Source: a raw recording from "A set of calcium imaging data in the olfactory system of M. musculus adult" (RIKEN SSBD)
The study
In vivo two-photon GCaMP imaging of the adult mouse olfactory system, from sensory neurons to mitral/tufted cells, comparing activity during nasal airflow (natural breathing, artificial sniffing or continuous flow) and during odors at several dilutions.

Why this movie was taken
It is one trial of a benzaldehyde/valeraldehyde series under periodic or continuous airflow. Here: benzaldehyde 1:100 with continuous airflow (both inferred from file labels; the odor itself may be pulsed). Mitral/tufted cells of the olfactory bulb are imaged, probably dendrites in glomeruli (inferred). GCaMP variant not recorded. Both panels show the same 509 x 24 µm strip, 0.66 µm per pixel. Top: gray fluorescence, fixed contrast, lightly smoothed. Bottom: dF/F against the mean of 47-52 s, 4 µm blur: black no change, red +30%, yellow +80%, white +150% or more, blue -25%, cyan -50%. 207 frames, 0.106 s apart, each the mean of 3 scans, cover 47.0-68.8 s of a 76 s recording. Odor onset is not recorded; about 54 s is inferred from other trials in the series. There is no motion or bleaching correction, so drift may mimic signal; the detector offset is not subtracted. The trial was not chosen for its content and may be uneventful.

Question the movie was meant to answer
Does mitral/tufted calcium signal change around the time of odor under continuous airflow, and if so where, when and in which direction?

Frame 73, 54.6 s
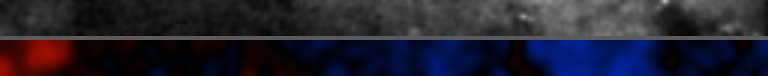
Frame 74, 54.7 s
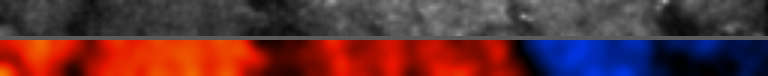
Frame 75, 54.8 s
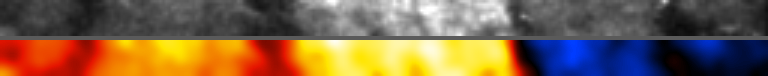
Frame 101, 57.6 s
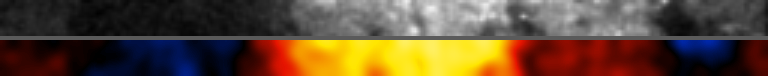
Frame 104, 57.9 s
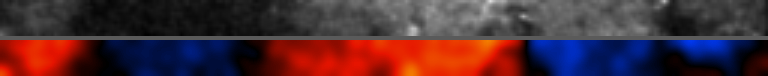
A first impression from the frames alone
Two glomerular outputs alternate almost half a cycle apart on one 0.6 s rhythm. Seen: from about 57.8 s the edge patch is high (27-30%) when the strongest territory is in its trough (57.9, 59.1, 59.6, 60.2 s) and low (about 5-15%) when that territory peaks (58.7, 59.4, 60.0 s). The edge patch rises first at onset, falls before its neighbor rises, and misses its next turn when the train ends. Inference: each odor pulse reaches the edge patch about 0.3 s earlier, through higher sensitivity, shorter latency or position in the epithelium. Alternatively, the edge patch could respond to a different phase of the pulse. Without periodic airflow, phase could still carry odor information.

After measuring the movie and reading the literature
One odor makes neighboring glomeruli take turns
In both benzaldehyde trials examined from one imaging field of a mouse olfactory bulb, a small edge patch of output-neuron signal peaked about 0.3 seconds before the strongest patch on all ten beats of a 0.6-second rhythm, so the two took turns, while valeraldehyde drove the same patches nearly together.

What would establish a cause could not be run: there is no nostril odor trace, no movie of the sensory axons and no block of inhibition. What follows is timing in one field, two trials per odor with continuous airflow, odors not interleaved.

The alternation is real. In movie 153 the edge patch and the strongest territory share a 0.60 s rhythm with the patch 0.48 cycle ahead, and it leads at 10 of 10 peaks by 0.27-0.32 s. The second benzaldehyde trial gives 0.49 cycle and 10 of 10. In 2 of 2 valeraldehyde trials of the same field the lead is 0.04-0.05 cycle.

Could processing have made it? Each frame averages three scans (0.106 s), so a cycle has nearly six samples and lags finer than about 0.05 s are soft, but averaging cannot reverse one region only. Blur, contrast and excerpting were the same for both odors. The color panel gives the same lag, both halves of the patch and of the train agree, and steady-state clipping is negligible. Shifts are at most 0.3 enlarged pixels.

The first reader thought each pulse reaches the patch about 0.3 s earlier. The order is right: the patch begins first, ends first and does not rebound. The size of the delay is not: first rise leads by 0.13-0.16 s with benzaldehyde and 0.11-0.14 s with valeraldehyde, yet the settled leads differ widely. Most of the difference is the strongest territory peaking at 0.55 s instead of 0.36 s after the patch's clock. Its first peak is already late with benzaldehyde, so I do not claim that the phase builds up over several pulses.

In 2 of 2 benzaldehyde trials, and 0 of 2 valeraldehyde trials with continuous flow, later glomeruli dip as the patch rises, deeper than any of 40 overlapping baseline windows. Early inhibition may delay them, but slow sensory drive would look similar and I rate the two about equally.

Against a broad claim: in two periodic-flow trials the first-rise lead is nearly absent and the lag varies with sub-region; the patch is only weakly modulated by valeraldehyde; and its dark border shares its phase.

The nearest paper I opened, PMC6397951, reports glomerulus-specific onsets spread over about 150 ms, and PMC8059884 describes odorant-specific input latencies. What is left is the mismatch between equal first-rise lead and odor-specific settled phase. The probable source, Iwata and colleagues 2017, was seen only as a citation and may well show it. I regard this as a clean case of a known kind.

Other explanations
1. Purely feedforward sensory timing (affinity, rise time, adaptation or nasal sorption that differs by odor). FOR: A is first at every pulse and stops first; C2's first peak is already 0.50 s after A's onset with benzaldehyde against 0.38-0.39 s with valeraldehyde; published onset spread between glomeruli is about 150 ms (PMC6397951). AGAINST: a fixed latency alone fails, since first-rise lead is equal for both odors; dips before excitation are not explained. About 40% as the whole cause.
2. Edge patch responds to the OFF phase or rebounds from inhibition. FOR: A's high phase coincides with C2's trough. AGAINST: A starts before C2 and does not rise after the last C2 peak. About 5%.
3. A is cut short by inhibition when C2 rises. FOR: A peaks only about 0.07 s before C2 starts rising, within one frame. AGAINST: with valeraldehyde C2 rises as strongly and A is not inverted, though weakly modulated. About 15%, and compatible with the best explanation.
4. Motion, background subtraction, clipping or averaging. AGAINST; the same pixels give opposite phase relations for the two odors. Under 2%.
5. Delivery: valve-locked flow or odor timing that differs between trials. FOR: no trace. AGAINST: no rhythm before odor in the 4 continuous trials (R2 <= 0.20), and a delivery delay would move both regions together. About 5%.

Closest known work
NEAREST OPENED: PMC6397951 (passages): onset latencies of juxtaglomerular cells are set by the glomerulus, about 150 ms total spread, aldehydes at 1:100. Same: glomerulus-specific timing, close to the 0.11-0.16 s first-rise lead. Differs: interneurons, breathing mice, no settled antiphase. Left as new relative to it: in one field, a pair with equal first-rise lead for two odors settles half a cycle apart for one and nearly together for the other.
PMC6597857 (opened, passages): mitral/tufted latencies and durations more diverse than sensory input; inhibition proposed for late responses. Differs: 0.25 Hz inhalations, no alternating pair.
PMC8059884 (opened, passages): states that sensory inputs have glomerulus- and odorant-specific latencies. Supports the feedforward rival and narrows what is new.
PMC9145232 (opened, passages): mitral/tufted cells couple to 2 and 20 Hz odor pulses with flow held constant. Differs: no phase comparison between glomeruli in passages read.
PMC6397952 (opened, passages): increment and decrement coding; relevant to the OFF rival.
PMC7378796, PMC3027679 (opened, passages): sniff-locking and flow effects.
NOT OPENED: Iwata et al. 2017 Neuron, likely the closest of all and probably containing these trials.

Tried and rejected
Missed turn of A at train end: rejected, 10 peaks each. OFF response or rebound: unlikely from order at both ends. Motion, repeats, clipping: unlikely. Fixed delay between glomeruli: rejected by valeraldehyde. Phase inherited from a pre-odor flow rhythm: none visible in 4 continuous trials, whereas the same fit finds it in the periodic trials (R2 0.85-0.97); there A lags C2 by 0.14-0.16 cycle, which is not the benzaldehyde phase.

AGAINST MY READING: (a) peak lead in benzaldehyde pulse 1 is already 0.28 and 0.22 s, so I withdraw the claim that the phase is built over the first pulses; only rise and trough leads grow (0.12-0.22 to about 0.30 s). (b) In the two periodic trials the first-rise lead is 0.00-0.05 s, though airflow oscillation contaminates it, and no odor-specific dip is seen. (c) With valeraldehyde A is weakly modulated (R2 0.72-0.83) and its maximum-slope lead is 0.10-0.11 s with SD 0.09-0.10, so 'in step' is approximate. (d) Neuropil shares the phase.

